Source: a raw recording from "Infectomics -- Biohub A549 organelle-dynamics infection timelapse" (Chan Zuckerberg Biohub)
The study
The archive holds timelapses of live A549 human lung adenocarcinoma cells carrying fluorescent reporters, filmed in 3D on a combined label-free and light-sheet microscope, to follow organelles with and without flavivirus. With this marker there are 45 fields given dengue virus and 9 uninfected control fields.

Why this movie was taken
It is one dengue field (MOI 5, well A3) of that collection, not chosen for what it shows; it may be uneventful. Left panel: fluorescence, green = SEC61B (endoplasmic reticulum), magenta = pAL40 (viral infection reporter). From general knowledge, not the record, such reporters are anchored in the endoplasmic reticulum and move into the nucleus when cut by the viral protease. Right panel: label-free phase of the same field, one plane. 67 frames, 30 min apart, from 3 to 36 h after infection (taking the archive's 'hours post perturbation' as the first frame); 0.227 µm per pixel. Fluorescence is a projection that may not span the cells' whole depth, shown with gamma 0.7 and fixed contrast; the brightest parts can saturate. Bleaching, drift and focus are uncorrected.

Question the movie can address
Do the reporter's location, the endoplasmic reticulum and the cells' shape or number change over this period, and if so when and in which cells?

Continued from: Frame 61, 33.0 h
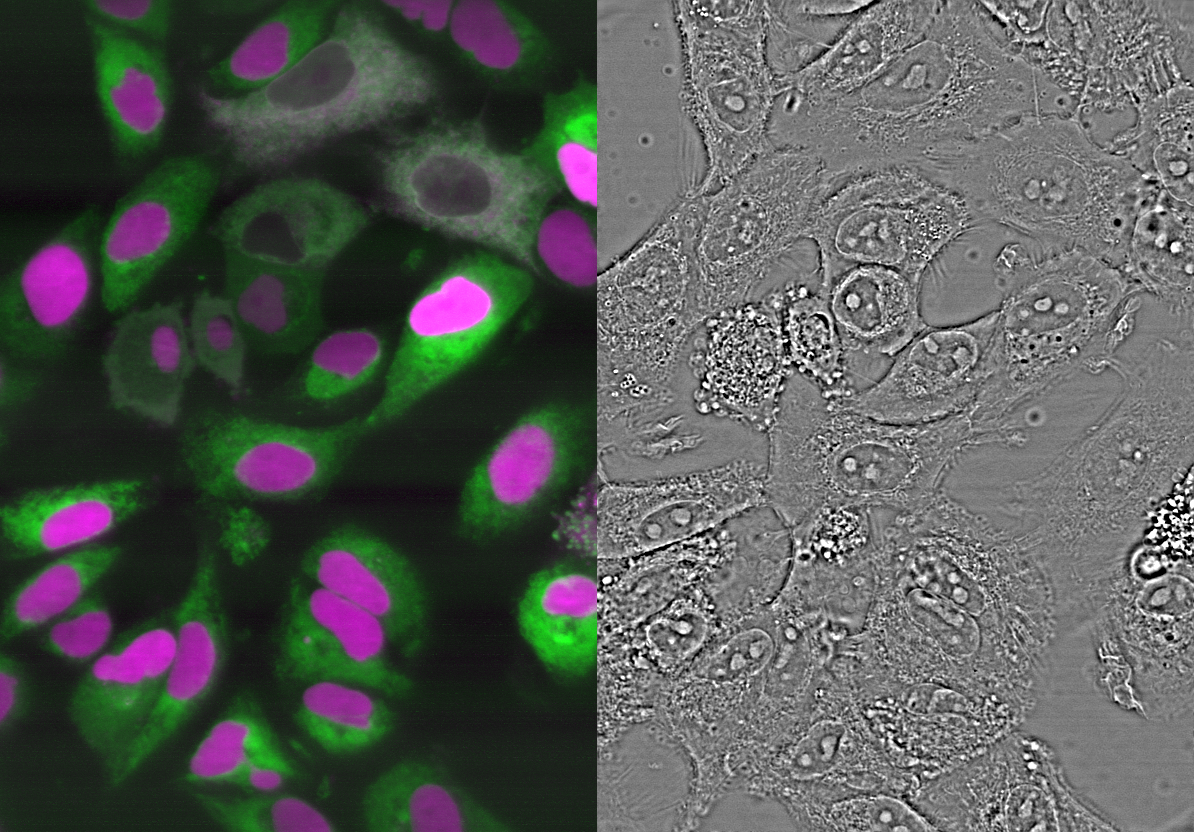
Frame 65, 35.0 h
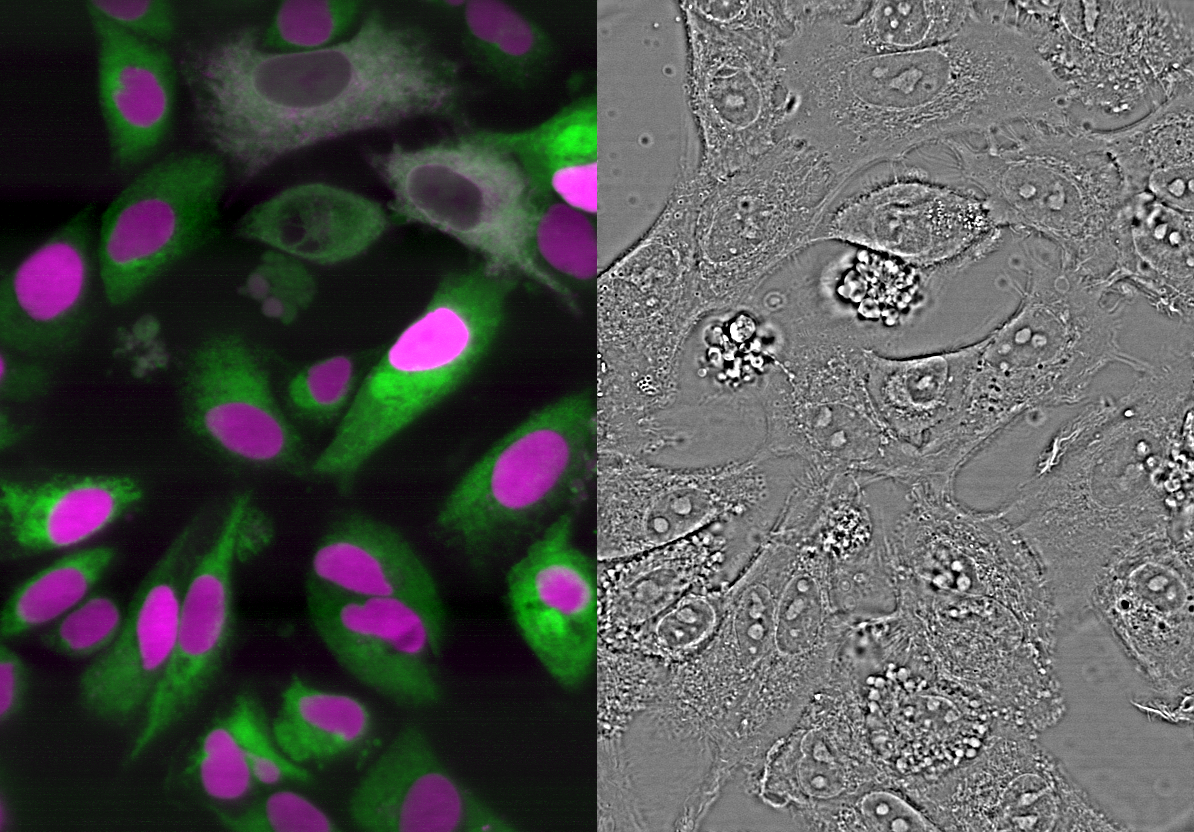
Death now runs through one small group of A549 cells, the dim pair and its recent progeny. The smaller new daughter rounds at 33.5 h and is a cluster of blebs by 34 h. Its larger sister is still spread with reporter in its nucleus at 34 h, but collapses by 34.5 h. The remaining cell of the pair keeps a notched, reporter-bearing nucleus at 34.5 h, then becomes a blebbing body with pAL40 in small clumps by 35 h. Each collapse takes about half an hour or less, suggesting apoptosis. The daughters' respreading at 33 h was therefore only brief recovery. Shared ancestry, signals from dying neighbours or dengue could explain the sequence; far brighter nuclei survive nearby.

The lowest dark-nucleus cell narrows into a spindle, and SEC61B strands cross its nuclear area from about 33.5 h, perhaps from folding, vacuoles or infolding of the envelope before mitosis. A lower cell contracts amid refractile vesicles but retains nuclear reporter. All three dark-nucleus cells still show no nuclear accumulation.

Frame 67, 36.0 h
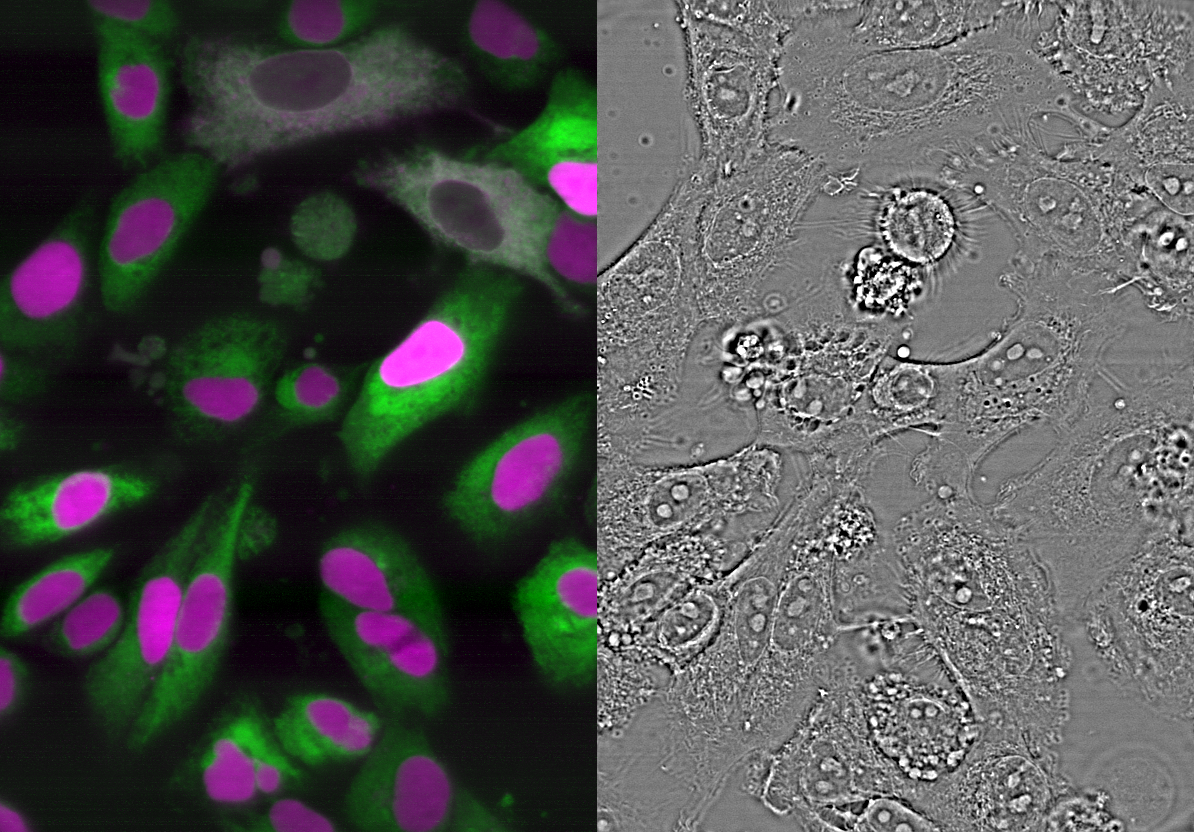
The lowest dark-nucleus A549 cell leaves the spread state: it is ovoid by 35.5 h and by 36 h a sphere ringed by retraction fibres, with no distinct dark nucleus and SEC61B mottled throughout. This could be mitosis or early death; smooth rounding favours mitosis, and the SEC61B strands across its nuclear area at 35 h fit envelope infolding beforehand, but no chromosome plate is clear and the movie ends too soon to decide. The sphere shows no concentrated pAL40. The two upper sisters still hold reporter in the cytoplasm and exclude it from their nuclei, so with no sign of protease activity at 36 h they may be uninfected, or may carry a reporter that is not being cut.

A cell beside the fresh debris contracts, its nucleus flattening while SEC61B becomes a coarser mesh with small gaps around vesicles, suggesting stress or vacuolation. The lower vesicle-filled cell also draws in on retraction fibres. Both keep nuclear pAL40, so their envelopes still contain it. Most other survivors retain continuous ER.

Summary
Dengue makes its polyprotein at the ER, where the viral protease helps cut it. The pAL40 reporter probably stays at that membrane until cleaved, then enters the nucleus. At 3 h no A549 nucleus clearly accumulates reporter. Nuclei begin to exceed their cytoplasm at about 7.5–8.5 h, total nuclear signal reaches half its maximum near 13 h, and by 14.5 h nearly all nuclei have filled except in three upper cells. A similar reporter in dengue-infected U2OS cells began at about 8 h and was half-maximal at about 14 h (PMC9640912). The cytoplasm empties in step, losing about two-thirds of its signal by 15 h against about a quarter in two uninfected fields. Filling occurs in undivided cells too, so mitosis is not required. When filled cells divide, the opened envelope releases the pool and daughters reimport it within about an hour, as expected of soluble, import-competent protein. One division at about 12.5 h instead gives daughters whose nuclei stay dark, as their mother's was.

Divisions are frequent until about 18 h; after that the only clear ones are at about 22 and 32 h. Cells die by rapid, apoptosis-like blebbing at about 15, 27, 30 and 34–35 h, while many brighter nuclei survive. The ER deforms with cell shape and mitosis but stays continuous in most survivors. One dark-nucleus cell ends as an unresolved sphere.

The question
The movie answers partly. Reporter location clearly changes in most cells between about 7.5 and 14.5 h. Nuclear signal then peaks near 21 h and fades by roughly 30% by 36 h, from bleaching, turnover or lower synthesis. A second dengue field fills its nuclei in the same way, whereas in two uninfected fields of one well nuclei do not fill through 36 h, even after mitosis, apart from a few pAL40-rich cells with reporter spread over nucleus and cytoplasm alike. Infection is therefore the likely cause, though without a cleavage assay or viral stain protease activity is inferred. Two upper sisters keep reporter in the cytoplasm and out of the nucleus to 36 h; the third dark-nucleus cell has too little reporter to judge well. ER shape changes mainly with spreading, rounding and death. SEC61B brightness falls in infected and uninfected fields alike, so no ER expansion is shown, and the late coarse mesh in one cell is not specific to virus. Cells divide, crowd, deform and sometimes die. One uninfected field shows at least eight divisions between 22 and 33 h against two here, suggesting slower cycling, but single fields cannot settle it, and movement across the field edge prevents a reliable net count. Infection cannot be assigned as the cause of death.

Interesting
1. Dark nuclei persist after mitosis in the 12.5 h lineage, while an adjacent dividing lineage fills. The two mothers already differed: by 12 h one nucleus held about 1.4 times its cytoplasmic reporter, the other about half. The dark cells may be uninfected, restrict dengue or carry uncleaved reporter. The difference is certain, its cause is not. Staining for NS3 and viral RNA, blotting for cleavage in sorted cells and a protease-dead reporter would test this.

2. Death clusters among kin and neighbours: two sisters at about 15 h, some 4.5 h after their birth, then two newborn sisters and their mother's neighbour in the dim pair at 34–35 h. Faulty division, inherited damage, local signalling or shared infection could explain it; I have low confidence in any one. Lineage tracking across infected and control fields, with a caspase reporter and inhibitor, would test for excess clustering.

3. Bright cytoplasmic pAL40 puncta decline steadily, to little more than half their density by 14.5 h and about a tenth by 36 h. Uninfected fields lose about three-quarters, so most of the loss needs neither infection nor nuclear entry. Puncta could be lysosomes or aggregates being cleared, and bleaching or focus may contribute. I am sure of the decline, not of its cause. LAMP1 labelling and lysosome inhibition would test this.

